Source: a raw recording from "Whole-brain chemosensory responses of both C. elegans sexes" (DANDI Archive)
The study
Adult C. elegans hermaphrodites and males (NeuroPAL strain with GCaMP6s in all neuronal nuclei) are held in a U-shaped microfluidic trap, so head and tail share one field. Food, pheromone, odour, salt, osmotic and toxic cues flow past the nose in random order, each for 15 s followed by 45 s of buffer, to compare responses across the brain between the sexes.

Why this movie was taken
It is one recording of many, not chosen for what it shows, so it may be uneventful. An adult hermaphrodite gets isoamyl alcohol 1:100 (strong odour) from 15.4 to 30.5 s, its first presentation in the recording, with buffer before and after. Left panel: head on the left, nose up; tail on the right; mid-body out of view. Green is GCaMP6s (brighter means more calcium), magenta a calcium-insensitive red nuclear marker; small specks along the body can be gut autofluorescence. Right panel: the same head enlarged 2x, GCaMP6s alone in gray. Clip 0 to 59.77 s, 160 frames, about 0.38 s apart; left-panel pixels 0.4 µm. Each frame is a maximum projection of 23 smoothed planes, so nuclei at different depths can overlap. Contrast is fixed; motion and bleaching are uncorrected.

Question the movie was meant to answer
Does GCaMP6s signal in head or tail nuclei change around odour delivery or removal, and if so, where, when and in which direction?

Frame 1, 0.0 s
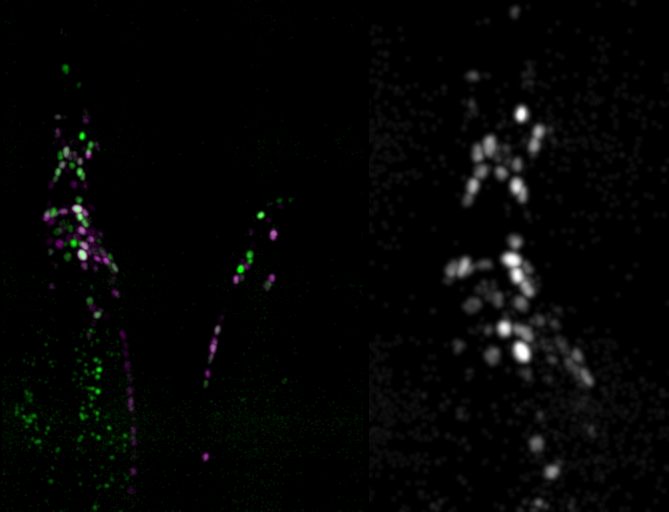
The nervous system of an adult hermaphrodite is at rest in buffer, 15 s before its first isoamyl alcohol pulse. Its 302 neurons cluster in ganglia: an anterior group toward the nose, then, behind a nucleus-poor gap that is probably the nerve ring neuropil, the crowded lateral and ventral ganglia. The ventral cord trails backward as a file of nuclei with strong red marker and little GCaMP6s, and the tail ganglia form a smaller group.

Amphid sensory neurons extend ciliated dendrites to the nose, but their nuclei lie behind the ring, so an odour response should appear there. In other work, AWC is inhibited by attractive odours and rebounds on removal, whereas strong isoamyl alcohol also recruits other sensory neurons, including nociceptive ASH. These drive interneurons that choose between forward movement and reversal. Tail phasmid neurons also sense chemicals, but the odour is directed at the nose.

Baseline GCaMP6s is uneven: a few nuclei behind the ring and one in the anterior group are very bright, many neighbours are dim, and several tail nuclei are bright. One frame cannot separate high calcium from high reporter expression, so only later changes will identify activity. Without NeuroPAL colours, individual identities remain uncertain. The mid-body specks are probably gut autofluorescence.

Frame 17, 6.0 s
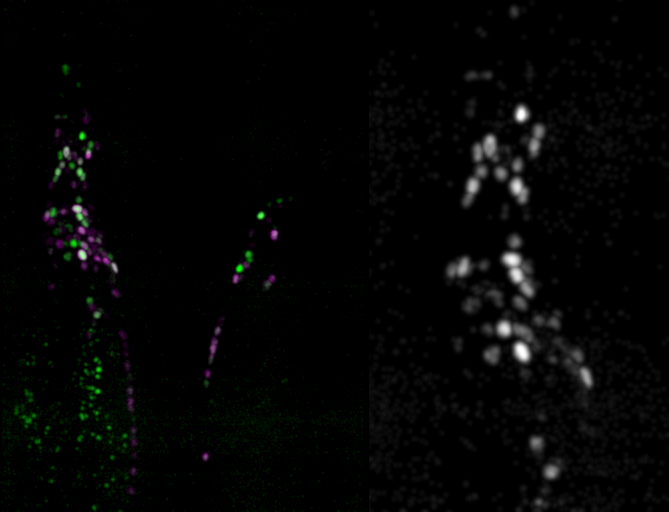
Several neurons are already changing, more than 9 s before the odour is due. The clearest lies at the rear end of the ventral file of nuclei behind the nerve ring, probably at the retrovesicular ganglion, where the ventral cord begins. Its GCaMP6s-labelled signal climbs about 1.6-fold by 6.0 s, but its red-marker signal climbs more, about 2.5-fold. A second, dim nucleus farther forward and deeper in the ganglia gains even more red-marker signal over the same seconds.

A calcium-insensitive marker should not do this. A shift in depth could brighten both signals, but it should scale them alike and carry neighbours along; many neighbours stay level, and the rear nucleus keeps its place. The other reading is that the two labels are exchanged here, so that calcium appears in the red-marker signal and leaks weakly into the other. Then this is ongoing activity without a stimulus, as in other restrained worms, where command and motor neurons also change in buffer alone (PMC13661047).

The bright GCaMP6s-labelled nuclei with little red-marker signal stay nearly constant, as a structural label would. The cells cannot be identified here.

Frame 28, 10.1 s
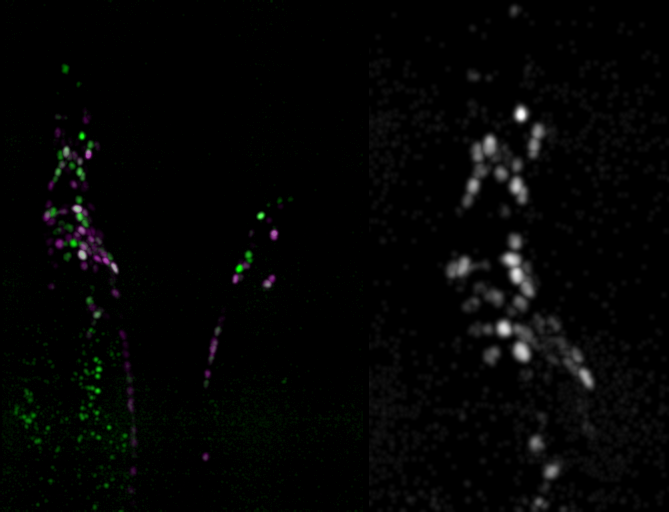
The nervous system is switching state in buffer, about 5 s before the odour, and the switch spans head, cord and tail. One group of neurons loses signal from about 5 to 7 s: nuclei of the ring-side column, cells on both arms of the anterior group, and ventral cord nuclei on the head and tail sides, several to about half by 10.1 s. A second group gains: nuclei at the rear edge of the anterior group, some in the ganglia behind the ring, and one tail nucleus that roughly triples. The neuron at the rear of the ventral file stays high, so its rise lasts several seconds.

These changes are large in the red-marker signal and only faintly copied in the GCaMP6s-labelled one. Opposed, synchronous changes in widely separated cells, between neighbours that hold still, are hard to explain by a drifting head. They resemble the opposed command and motor groups of other restrained worms, where AVA and RME neurons are anticorrelated (PMC13661047). So the red-marker signal is probably the one reporting calcium.

Which group is forward- or reversal-like cannot be told without cell identities. The odour will arrive in the middle of an ongoing cycle.

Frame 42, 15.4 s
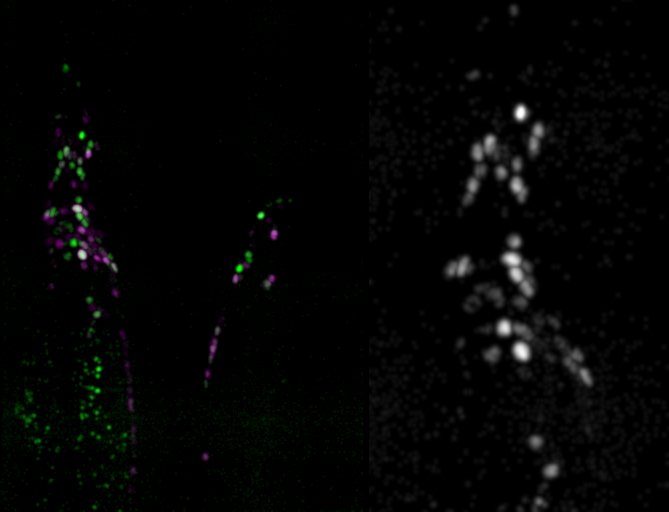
The two opposed groups of neurons begin to turn back before the odour arrives. The falling group bottoms out at about 12 to 13 s in the ventral cord and ring-side column, then starts to climb; by 15.4 s several cord nuclei have regained about half of the ground they will hold later, though the anterior cells have not yet turned. The opposed group peaks at about 12 s and falls, including its tail member and nuclei at the rear edge of the anterior group. The neuron at the rear of the ventral file also declines from about 12 s.

The two very bright nuclei, one at the front of the ring-side column and one at the ventral back of the ganglia, dip and recover with the first group. Their red-marker signal is off the display scale, so the GCaMP6s-labelled signal shows the dip, probably as leakage.

Head, cord and tail turn together, which fits a network changing between motor states better than local movement. In worms, AVA interneurons contact all the A-type motor neurons of the reversal circuit (PMC5780044), so cord neurons changing with head neurons is expected. Because the turn starts before 15.4 s, it is not an odour response.

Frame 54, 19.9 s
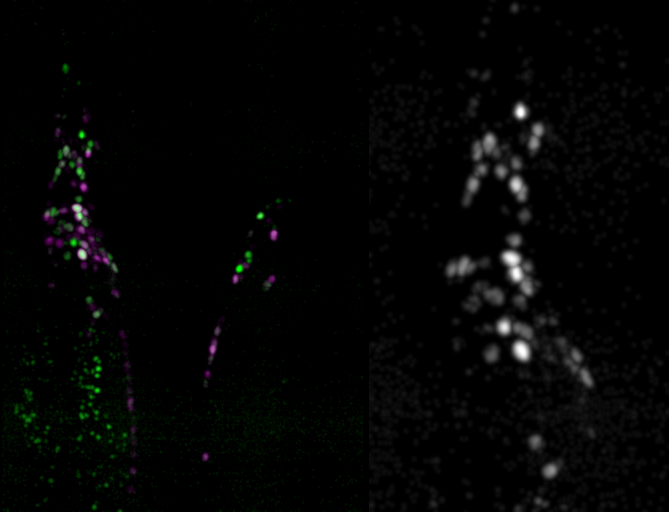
Isoamyl alcohol activates at least three head neurons about 1 s after the odour valve opens. A nucleus in the gap just ahead of the ring-side ganglia starts to brighten at about 16.5 s and is roughly ninefold brighter by 19.9 s. Behind the ring, a small nucleus reaches about four times its baseline by 17.7 s, and one near the side opposite the ventral cord about triples, peaking near 19.5 s. All three change mainly in the red-marker signal, with at most a weak copy in the GCaMP6s-labelled one, as expected if the labels are exchanged.

The common start, too soon after delivery for chance to be likely, makes these probable ON responses. A nucleus in the same gap does the same in a second worm given this odour. In other work 1% isoamyl alcohol depolarizes ASH and AWA (PMC8600271); the cells behind the ring could include these, but the one ahead of it lies where amphid sensory nuclei are not expected and may be downstream.

The ring-side column and tail-side cord neurons keep climbing, continuing a change that began before the odour, while the opposed group and the rear ventral neuron fall. The odour may speed this switch, but one pulse cannot show it.

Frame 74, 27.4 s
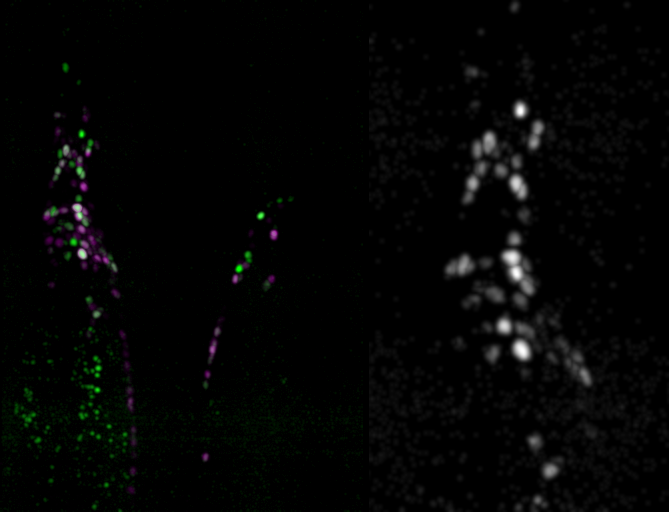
The odour-activated neurons now differ in how they hold their response. The nucleus in the gap ahead of the ring-side ganglia stays on a plateau through 12 s of isoamyl alcohol, so it follows the presence of the odour. The two neurons behind the ring adapt: the one on the side away from the ventral cord falls from its peak near 19.5 s by about 40% at 27.4 s, and the small one loses nearly a third between 19.9 and 27.4 s. Sustained and adapting sensory responses would give the circuit information on both odour level and onset.

The motor-state groups keep diverging. The ring-side column is high and level, the anterior cells of the same group still climb, and the tail-side cord neurons are high or slowly slipping, while the opposed group sinks to its lowest values, in the tail as well as the head. The neuron at the rear of the ventral file stays low.

The GCaMP6s-labelled nuclei hold nearly level, apart from faint copies of these changes. A drop in AWC calcium could be hidden in an already dim nucleus, so odour removal at 30.5 s will test for a rebound.

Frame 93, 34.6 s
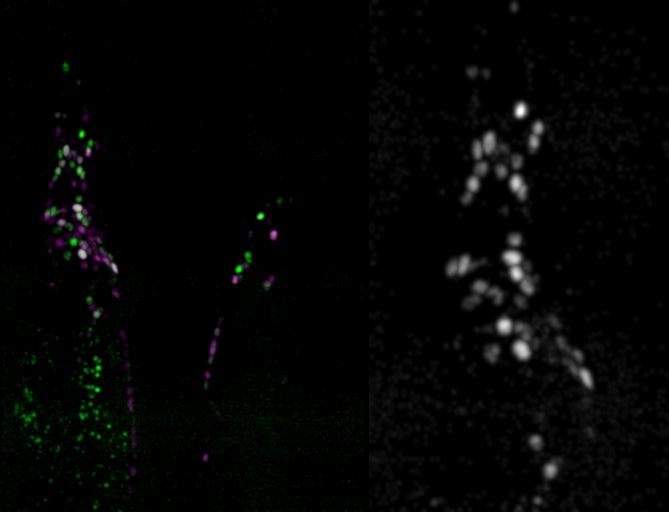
Odour removal turns the ON neuron off and an OFF neuron on. The nucleus in the gap ahead of the ring-side ganglia starts to fall at about 31.2 s and has lost some 70% of its signal by 34.6 s. A lateral nucleus behind the ring, silent through the odour, starts at about 31.5 s and rises about 20-fold by 34.6 s in the red-marker signal, with a smaller copy in the GCaMP6s-labelled one. In AWC, calcium rises within 1 s of odour removal and peaks within 10 s (PMC3426523), and AWB also rebounds after 1% isoamyl alcohol (PMC8600271). The timing and position suit either, though identity is unproven. A nucleus in a comparable place in a second worm does the same.

The neuron at the rear of the ventral file climbs again, more than doubling from 30.4 s, and a dimmer nucleus ahead of it rises with it from about 31 s. Both also rose together before any odour, so they may follow the motor cycle.

That cycle turns too: ring-side, anterior and cord neurons of the first group fall, fastest near 33.5 s, while the opposed group begins to rise. Removal may have triggered this switch, but a spontaneous one is possible.

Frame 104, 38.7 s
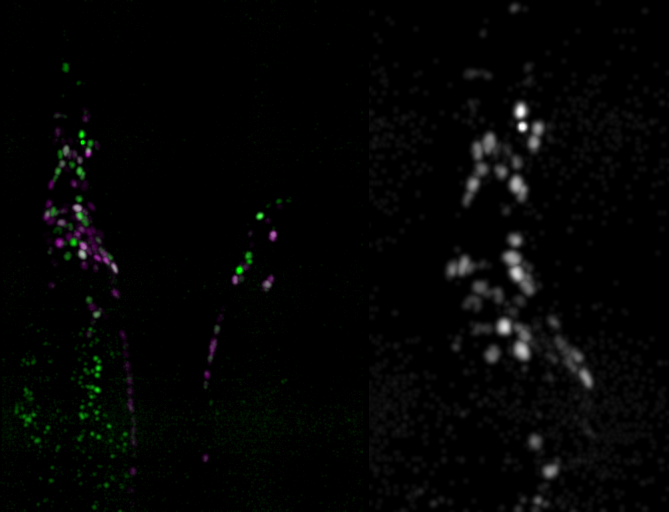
The OFF response passes its peak while the brain-wide state completes its switch. The lateral neuron behind the ring, the AWC or AWB candidate, peaks at about 35 s and by 38.7 s has lost roughly 30%, a fast rise and slow decay that fits a sensory rebound. The neuron at the rear of the ventral file peaks near 36.5 s and starts down.

The opposed motor-state groups cross in these seconds. The ring-side column falls by another third, the tail-side cord neurons fall by about 10 to 35%, and the two very bright nuclei of the same group begin to dim. The other group rises, fastest near 35 s: a nucleus beside the steady bright cell at the back of the ganglia nearly doubles, and its partner in the tail also doubles. The head and tail changes share their timing, so a common network state explains them better than local movement.

At 38.7 s an intense, compact source appears beside the bright anterior nucleus. It is absent one frame earlier and has no counterpart in the red-marker signal, so a detector event is more likely than a neuron filling with calcium.

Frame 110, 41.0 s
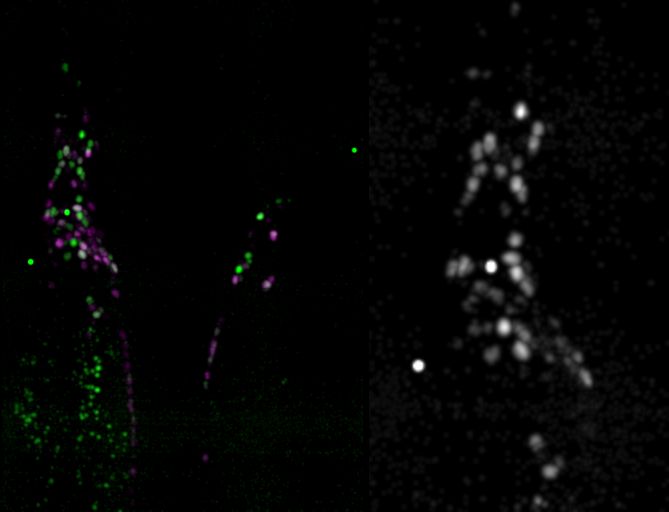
Eight to ten seconds after isoamyl alcohol has gone, the OFF response is decaying while the new network state builds. The lateral AWC or AWB candidate loses about another fifth of its signal since 38.7 s but remains many times above its level during the odour, as a slow rebound would. The neuron at the rear of the ventral file slides down by about a third. The gap neuron that followed the odour is back at baseline.

The second motor-state group keeps gaining. One nucleus beside the front of the ring-side column brightens by more than half in 2 s, and the tail member of the group gains about a quarter. The ring-side column, anterior cells and cord neurons of the first group continue to fall, and so do the two very bright nuclei that belong with them.

The intense source beside the anterior nucleus was gone by 39.1 s, too fast for GCaMP6s, whose signal takes longer to decay. At 41.0 s three similar spots appear at once, one among the head ganglia and two outside the worm. They are probably detector events such as cosmic-ray hits and not neural activity.

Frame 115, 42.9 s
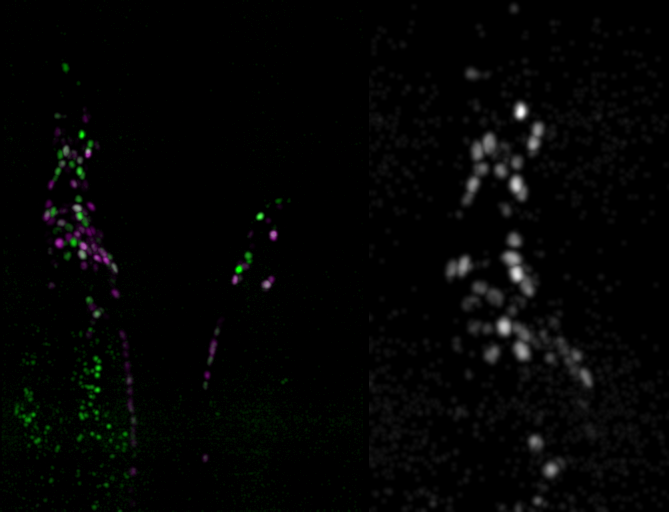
About 12 s after isoamyl alcohol left, the worm is well into the second network state. Neurons of the rising group now carry around 70% of the range they cover in this recording up to the end of their climb, both in the head and in the tail, and the first group is down to less than a fifth of its own. Since 41.0 s the ring-side column and cord nuclei have dimmed a little further, and the bright nucleus at the ventral back of the ganglia has lost another sixth.

The OFF neuron behind the ring goes on decaying and is at about half its peak, still far above its silent level during the odour. A half-decay of about 7 s suits a sensory rebound; in AWC, calcium can take about 40 s to return to baseline (PMC3426523). The neuron at the rear of the ventral file is also well below its recent peak, so its second rise has lasted about as long as its first.

No further neuron shows an abrupt onset. The shared change in head, cord and tail is therefore a slow motor-state drift that continues long after the cue, not a fresh odour response.

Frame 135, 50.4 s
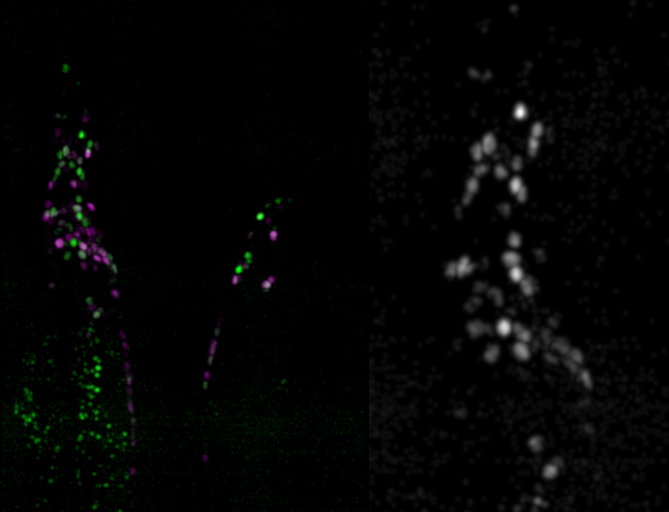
From 12 to 20 s after isoamyl alcohol left, the network settles into its second state. Neurons at the front of the ventral file brighten slowly together, one by about 30% since 42.9 s, and the nucleus beside the front of the ring-side column gains about half. The tail member of this group has nearly stopped rising. A similar but weaker rise in these cells occurred around 10 to 12 s, before any odour, so the group belongs to an ongoing cycle, with the odour at most influencing when it switches.

The first group continues down: ring-side, anterior and cord neurons are close to their lowest levels, and the bright nucleus at the ventral back of the ganglia loses more than a third of its remaining signal. The neuron at the rear of the ventral file falls by half while the cells ahead of it rise, so these neighbours belong to different functional groups.

The OFF neuron behind the ring halves again, and the lateral response is nearly over. The dim nucleus beside the steady bright cell at the back of the ganglia reaches the top of the display scale, so any further gain there would not show.

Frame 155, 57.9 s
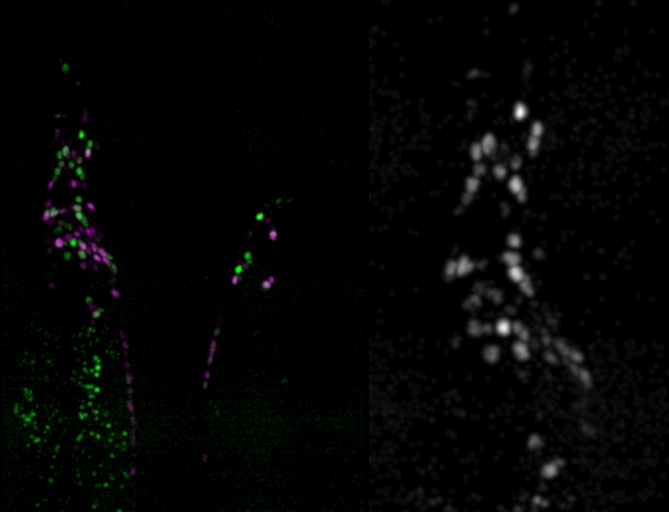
The second network state persists 20 to 27 s after isoamyl alcohol left. Its neurons in the head and tail hold near their maximum, the front of the ventral file still creeping upward and the tail nucleus slipping slightly, while the ring-side, anterior and cord neurons of the first group stay low. No rapid onset interrupts this, so the worm shows no late odour response. A state lasting this long after a 15 s cue resembles the prolonged AVA and RME changes of other restrained worms (PMC13661047).

The OFF neuron behind the ring has lost about another third and approaches the level it held before removal. The neuron at the rear of the ventral file is lower still and starts no third rise. One of the lateral pair of nuclei behind the ring brightens by about half in the red-marker signal while its GCaMP6s-labelled signal rises much less; it may be starting its own change.

The GCaMP6s-labelled nuclei, including the ring-side column, change little. They no longer carry the visible copy of the first group's activity, which is why they look dimmer than early in the recording.

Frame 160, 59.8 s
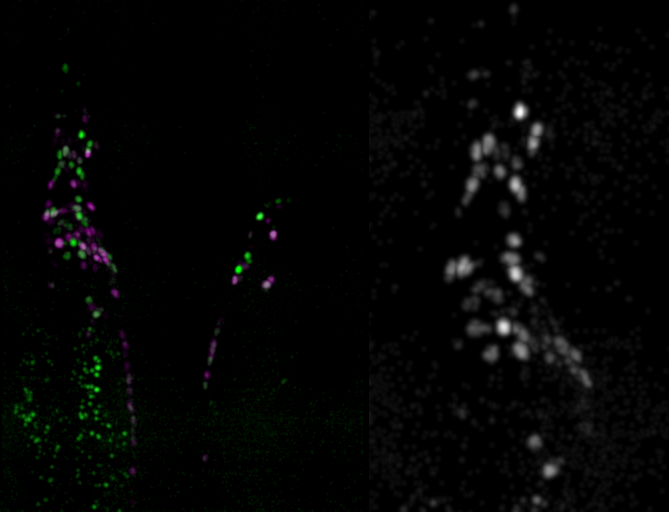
The clip ends with the nervous system still in its second network state, 29 s after isoamyl alcohol left. The neurons that rose after removal remain high in the head and tail, and the ring-side, anterior and cord neurons that were high during the odour remain low. The neuron at the rear of the ventral file starts no third cycle, and no new transient begins between 57.9 and 59.8 s. The OFF neuron behind the ring is nearly back to its silent level, so its rebound lasted some 25 s.

This worm's first isoamyl alcohol pulse therefore produces clear responses: neurons that switch on at delivery, one of them holding until removal, and one that rebounds when the odour goes. They appear in the signal labelled as the red marker, which here behaves like the calcium sensor, while the GCaMP6s-labelled signal behaves like a steady label with a little leakage. The channel assignment should be confirmed in the original data.

Names such as AWC, AWB or ASH remain guesses without NeuroPAL identities, and a single pulse cannot show whether the odour caused the state switches or only coincided with them.

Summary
Chemosensory neurons with endings at the nose detect odours and pass signals through the nerve ring to interneurons and motor neurons, which also cycle through activity states without stimuli in other restrained worms (PMC13661047). Both kinds of activity are visible here, but mainly in the signal labelled as the calcium-insensitive red marker. In nuclei where that signal changes strongly, the GCaMP6s-labelled signal follows by a nearly constant small fraction, about 6%, whatever the brightness of the nucleus. Movement would scale both signals alike in each nucleus. The two channels are therefore probably exchanged, with calcium leaking weakly into the structural label.

Read this way, two groups of neurons in the head, ventral cord and tail change in opposition. The first is high at the start, falls to a low at about 12 to 14 s, climbs through the odour and falls again after removal, fastest near 33.5 s. The other does the reverse and stays high to the end. On top of this, several head neurons respond to the odour itself. The neuron at the rear of the ventral file rose twice, to peaks near 8 to 10 s and 36 s, in both signals.

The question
Taken literally, GCaMP6s-labelled nuclei show no clear independent response. With the channels exchanged, the answer is yes. After delivery at 15.4 s, at least three head neurons rise from about 16.5 s: one ahead of the ring-side ganglia, about ninefold and sustained until removal, and two behind the ring that adapt. After removal at 30.5 s the sustained neuron falls from about 31.2 s, and a lateral neuron behind the ring rises about 20-fold from 31.5 s, peaks near 35 s and decays over some 25 s. Corresponding sustained ON and OFF responses occur in a second hermaphrodite given the same odour. The lateral cell could be AWC or AWB, both of which respond to removal in other work (PMC3426523, PMC8600271), but identity is unproven. In the tail and cord, neurons follow the opposed network states. Their turn before the odour was spontaneous; the switch after removal may or may not have been triggered by it.

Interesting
1. The channel labels probably need correcting. I am fairly sure, because five other recordings of this dataset show a similarly small leakage (about 5 to 8%). The channel metadata of the original volumes would settle it.

2. The sustained ON neuron lies ahead of the ring-side ganglia, where amphid sensory nuclei are not expected. It may be an anterior-ganglion cell driven by the amphid neurons, which is a guess. NeuroPAL identification, and recordings from worms with amphid transmission blocked, would test it.

3. The first motor-state group began to recover about 3 s before delivery, and the groups switched again 2 to 4 s after removal. Odour removal may push a network that already cycles by itself, with low confidence from one pulse. Repeated pulses given at different phases of the cycle, against buffer-only recordings, would show whether the switch is locked to the cue.

